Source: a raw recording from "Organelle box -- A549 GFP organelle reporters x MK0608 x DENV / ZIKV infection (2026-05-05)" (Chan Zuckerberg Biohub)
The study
Live human lung adenocarcinoma A549 cells carrying one GFP organelle marker and one mCherry virus reporter are filmed with or without dengue (DENV) or Zika virus, in MK-0608 (blocks viral genome replication) or its solvent DMSO.

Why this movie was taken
One of 16 fields of the uninfected, 30 µM MK-0608 well for this marker; uninfected DMSO well B2 is the vehicle comparison. Fields may overlap and are not independent replicates; this one was not chosen for what it shows. Top left: GFP-SEC61B (endoplasmic reticulum), maximum projection, perhaps not the cells' whole depth. Top right: label-free phase, one plane. Bottom left: mCherry pAL40, a DENV infection sensor; from general knowledge, not the record, such sensors are ER-anchored and move to the nucleus when cut by viral protease. Bottom right: merge, GFP green, mCherry magenta. Spinning-disk confocal, 0.353 µm per pixel. Four frames, 0, 6, 12 and 18 h after the first; cells can move, divide or detach unseen between them. No virus was added here. Fixed contrast, gamma 0.7, bright parts may saturate; no bleaching, drift or focus correction.

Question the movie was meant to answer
Without virus and with MK-0608, how do cell number and shape, the ER marker and the sensor's distribution look over 18 h, and does anything change?

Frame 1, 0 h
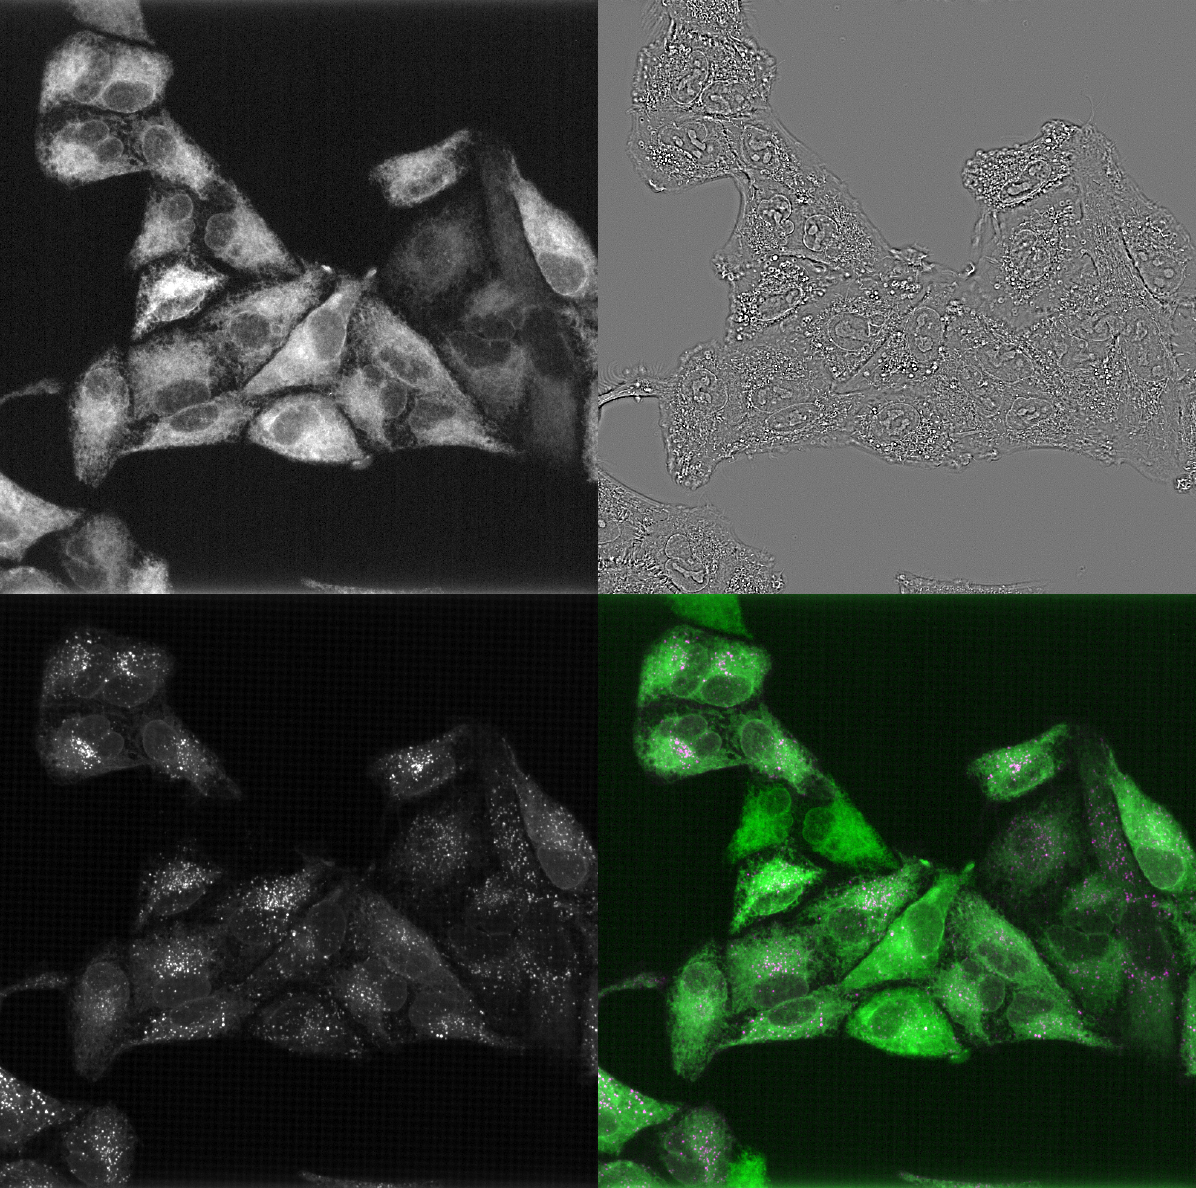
These A549 cells, a lung adenocarcinoma epithelial line, are growing as a spread, subconfluent sheet of nearly thirty cells, counting those cut by the edge, with bare substrate around it. GFP-SEC61B, a subunit of the ER channel that admits new proteins, marks a network densest beside the nucleus, lacy toward the cell edges and continuous with the nuclear envelope, which rims each dark nucleus. The sensor should stay tethered to the ER until a dengue protease cuts it and frees mCherry to enter the nucleus. MK-0608, a nucleoside analogue, is known to block the viral RNA polymerase; with no virus here, the well tests whether the drug itself disturbs the host cells and how the uncut sensor behaves.

At the start the cells look healthy: they are flat, with clear nucleoli in phase, and none is obviously rounded in mitosis or blebbing. The sensor does not accumulate in nuclei, as expected without protease: its haze there averages about 0.6 of the nearby ER-rich level. That residue may be ER above and below the nucleus or a little free mCherry, so it sets the baseline for judging cleavage. Elsewhere the sensor gives a faint ER-like haze and nuclear rim, plus bright puncta often clustered beside the nucleus, which may be lysosomes holding acid-resistant mCherry, or aggregates. Expression is uneven: two neighbouring GFP-positive cells, and two more at the field edges, show almost no sensor and could not report cleavage, while several cells at one side of the island carry little GFP. Some cells show two or lobed nuclei, common in this aneuploid line.

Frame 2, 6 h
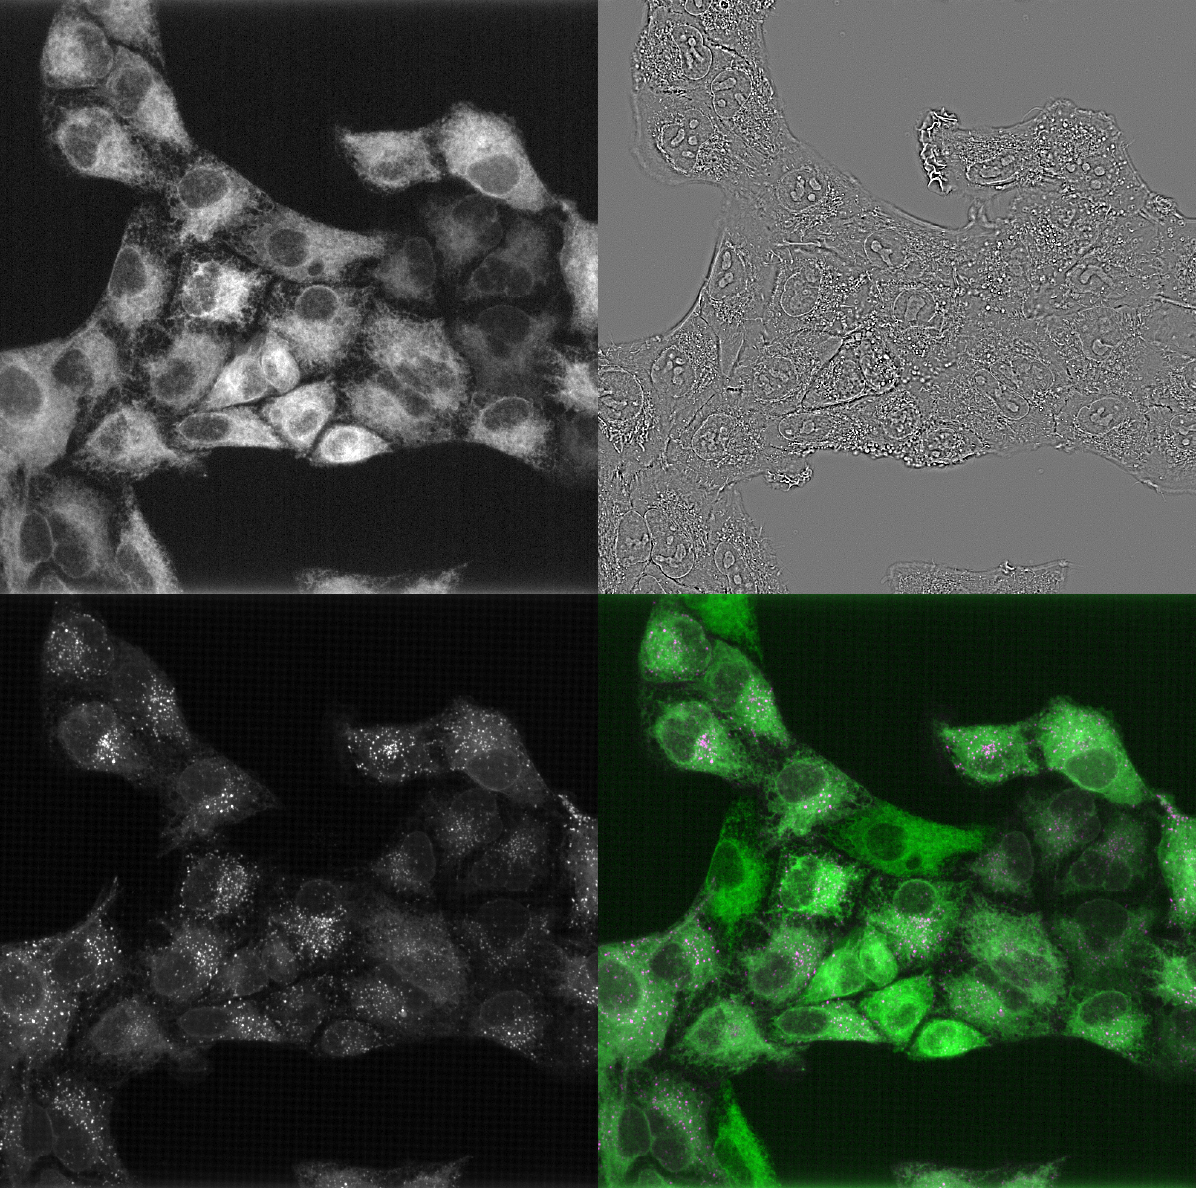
These uninfected cells keep migrating and probably dividing in MK-0608, so the drug has not visibly stopped growth or damaged them by 6 h. The island has joined the neighbouring group, partly because broad cells entered from outside where only a thin process had reached in. The bay of bare substrate between them has narrowed but is still mostly open. Ruffled phase texture at free margins suggests active lamellipodia. The two nearly sensor-free cells, side by side before, now sit apart with other cells between them, showing that neighbours exchange places as the sheet rearranges.

Near the free margin, two GFP-bright cells seem to have been replaced by four smaller, compact ones, probably daughters of two unseen divisions, though the gap prevents direct tracking. All four carry the sensor at roughly ordinary levels, at least ten times that of the sensor-free pair, so they remain able to report infection; only their sensor-to-GFP ratio is low, because their GFP is high. The two presumed mother cells had similarly low ratios, which fits the lineage.

The ER remains a perinuclear network thinning to lace at the edges. Sensor haze over nuclei has not risen relative to the ER, and the puncta remain largely perinuclear, with no sign of cleavage despite this turnover.

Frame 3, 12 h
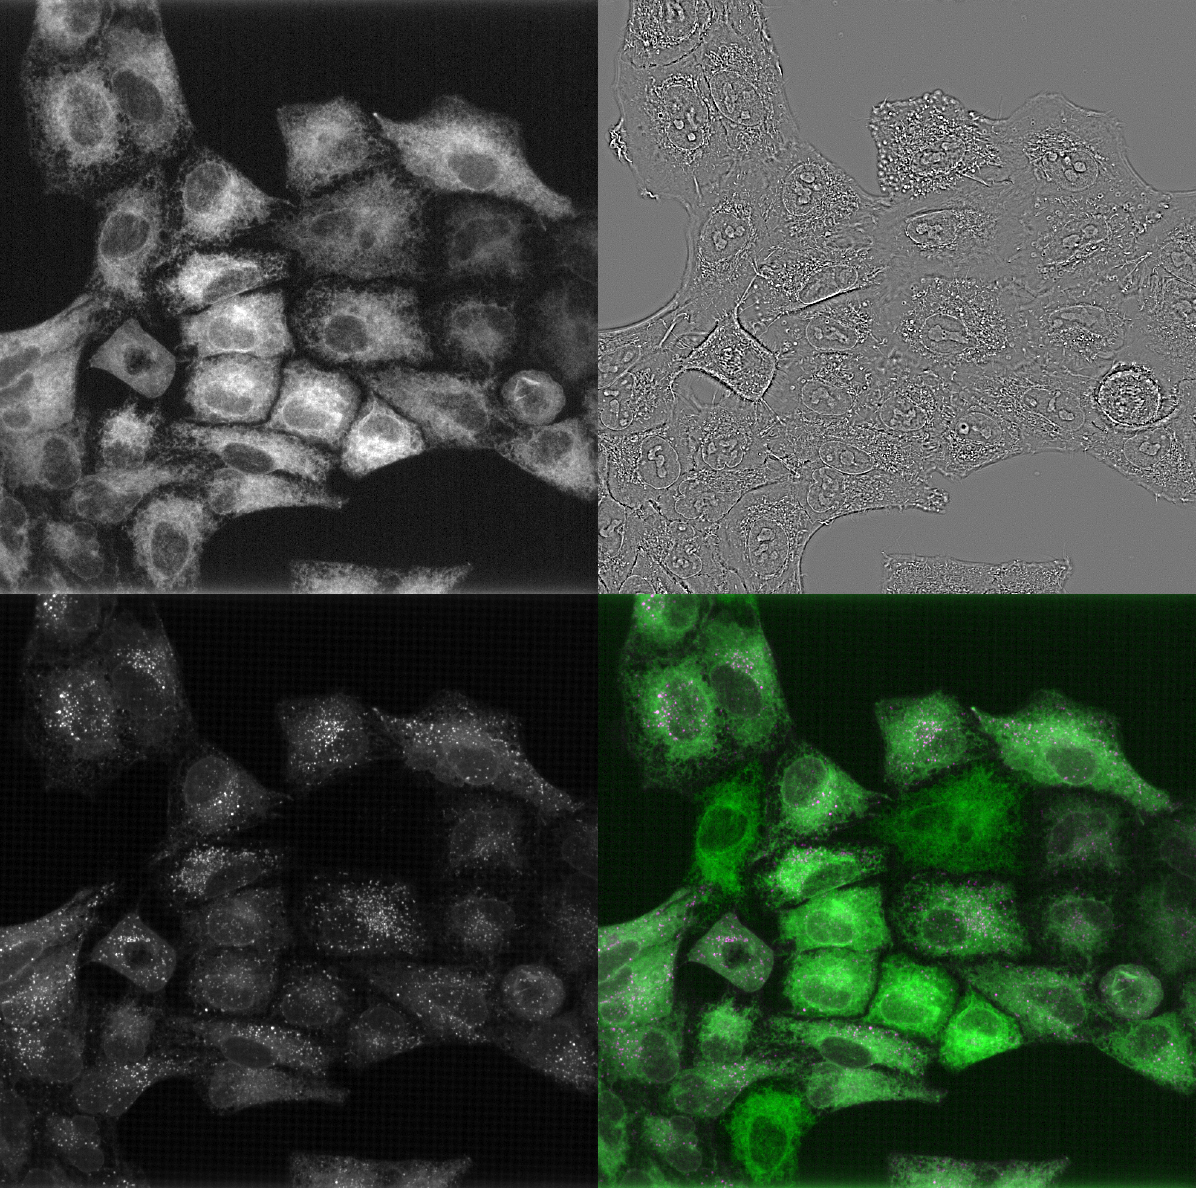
The uninfected sheet stays motile, and some cells are probably dividing, so 12 h in MK-0608 has not visibly halted growth. Cells have advanced into the gap along the lower margin, including a GFP-bright, nearly sensor-free cell from the neighbouring group. The four compact, GFP-bright cells near that margin have spread into broader neighbours with distinct nuclei, as young daughters would after mitosis, which strengthens the division reading.

One cell next to the low-GFP group has rounded up, with bright ER strands crossing it. Another has contracted to an angular body trailing thin retraction fibres; its ER is smooth around a ragged dark centre with no clear nuclear rim. Both are probably in mitosis, when the nuclear envelope merges into the ER and chromosomes exclude it, but without a DNA marker stress or detachment remains possible.

Interphase nuclei still show no sensor accumulation. The puncta persist, some gathered beside nuclei and others scattered, but they have dimmed: the brightest are about a third sparser per cell area than at 6 h, while total puncta density and the diffuse ER signal have changed little. Turnover, dilution by growth or bleaching of long-lived mCherry could each do this. In the rounded cell the sensor resembles the ER marker, so its diffuse signal is not evidence of cleavage.

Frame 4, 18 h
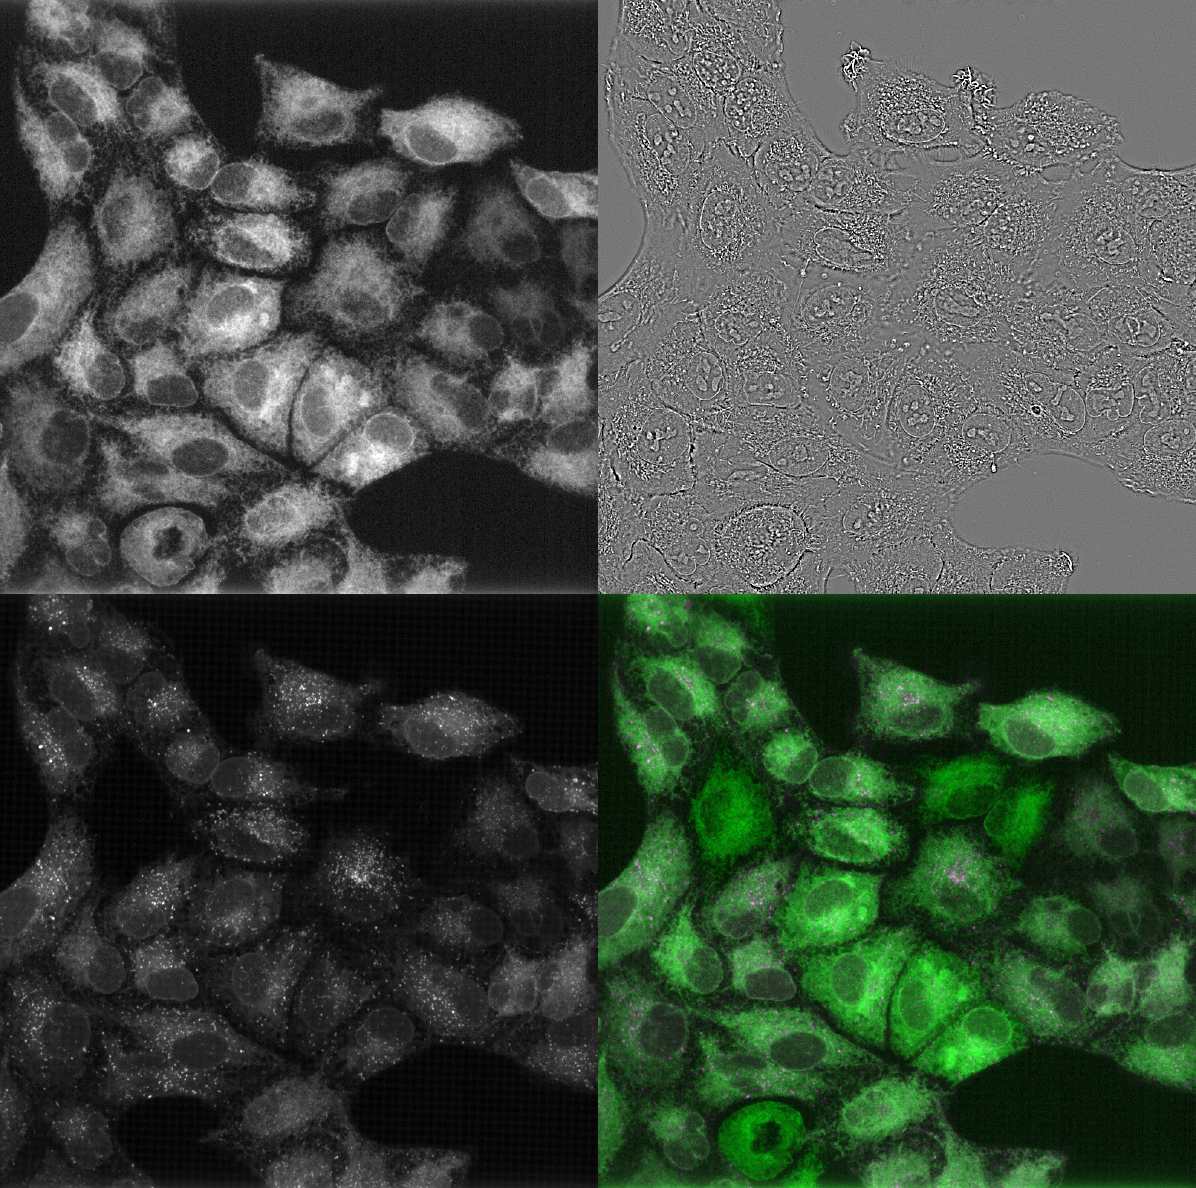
The uninfected cells are dividing well into 18 h of filming in MK-0608. A pair of small cells with re-formed nuclear rims stands where the rounded cell was, and three small cells surround the contracted cell's site, probably including its two daughters. This supports mitosis over dying or detachment, though the divisions went unseen. In the upper arm, one cell has been replaced by two touching cells, and another close pair beyond it has nuclei holding many small nucleoli, as expected soon after mitosis. A broad, nearly sensor-free cell, one of the original neighbouring two, has likewise been replaced by two smaller sensor-free neighbours, as daughters inheriting its low expression would be. The sensor-free cell near the lower margin has rounded, and its ER encircles a ragged dark centre without a nuclear rim, probably chromosomes in mitosis.

The sheet is more crowded and has bridged part of the lower gap, while the bodies of two upper-edge cells have drawn apart.

Three of the four GFP-bright margin cells now hold discrete SEC61B patches, a few micrometres across, near their nuclei. The diffuse sensor is also enriched there, about 1.4 to 1.8 times over adjoining ER, so the patches are probably locally crowded or stacked ER membrane rather than clumps of SEC61B alone; the cause is not shown. Interphase nuclei show no sensor accumulation, giving no sign of cleavage, and the puncta have dimmed further.

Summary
These uninfected A549 cells kept migrating and very probably dividing through 18 h in MK-0608. GFP-SEC61B marks an ER network that is dense around the nucleus, lacy at the periphery and continuous with the nuclear envelope. The sensor should remain on this membrane unless viral protease cuts it.

At 0 h nearly thirty cells, counting those cut by the edge, formed a spread, subconfluent sheet. By 6 h the islands had joined, neighbours had exchanged places, and four compact, GFP-bright cells stood where two had been. These had spread by 12 h, when two other cells appeared mitotic: one rounded and one contracted, with ER around a ragged dark centre. By 18 h small cells with nuclear rims occupied both sites, close pairs in the upper arm and a nearly sensor-free pair pointed to further divisions, and another cell looked mitotic. More than forty cells were then present, through division and entry from outside, and covered about 83% of the field against 57% at the start. Dense ER patches had appeared in three GFP-bright cells. The sensor did not accumulate in interphase nuclei in any frame, while its puncta dimmed.

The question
This movie answers the question partly. Cell number rose, cells stayed mostly flat and attached, and rounding fits mitosis better than death, because small cells replaced the 12 h candidates at 18 h. No clear death was seen, although cells could have been lost unseen. The ER kept its network, apart from the mitotic changes and the three patched cells. The sensor stayed ER-like and punctate; its haze over nuclei held near 0.6 of the perinuclear level in all four frames, so there was no sign of cleavage. What did change was the puncta: the brightest became about 58% sparser per cell area, while total puncta density and diffuse sensor barely moved. Three fields of the DMSO well also filled in, showed mitotic-looking cells, and lost 30 to 50% of their brightest puncta, so none of these changes needs the drug. With one well per condition and denser starting fields in DMSO, a modest drug effect on division or puncta cannot be excluded. Antiviral activity was not tested.

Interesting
1. Dense SEC61B patches appeared near nuclei in three of the brightest cells at 18 h, and the diffuse sensor is enriched in them too. They may be crowded or stacked ER. Overexpressed ER proteins, including tagged Sec61, can induce stacks, though whether GFP pairing drives this is disputed (PMC2737311); ER stress or a drug effect is possible. Dense ER also occurs in GFP-bright DMSO cells, but their brightness saturates. Confidence is moderate that the patches are real, low on cause. Electron microscopy, endogenous ER staining and matched unsaturated DMSO images would test this.

2. Low sensor expression seems inherited: one broad, nearly sensor-free cell at 12 h was replaced by two such cells at 18 h. This could reflect silencing or loss of the sensor gene, creating cells blind to infection. Confidence is moderate. Frequent imaging, sorting and regrowth, and measuring gene copy number would test it.

3. Sensor puncta persist in most cells, often clustered beside the nucleus, without matching SEC61B spots, yet dim over 18 h with and without drug. They may be lysosomes retaining mCherry, which resists acid quenching (PMC3931630), or aggregates; dilution by growth, turnover or bleaching of this long-lived pool could dim them. Confidence in the dimming is high, in identity and cause low. LAMP1 or LysoTracker labelling, blocking autophagy, and an unilluminated control field would separate these.

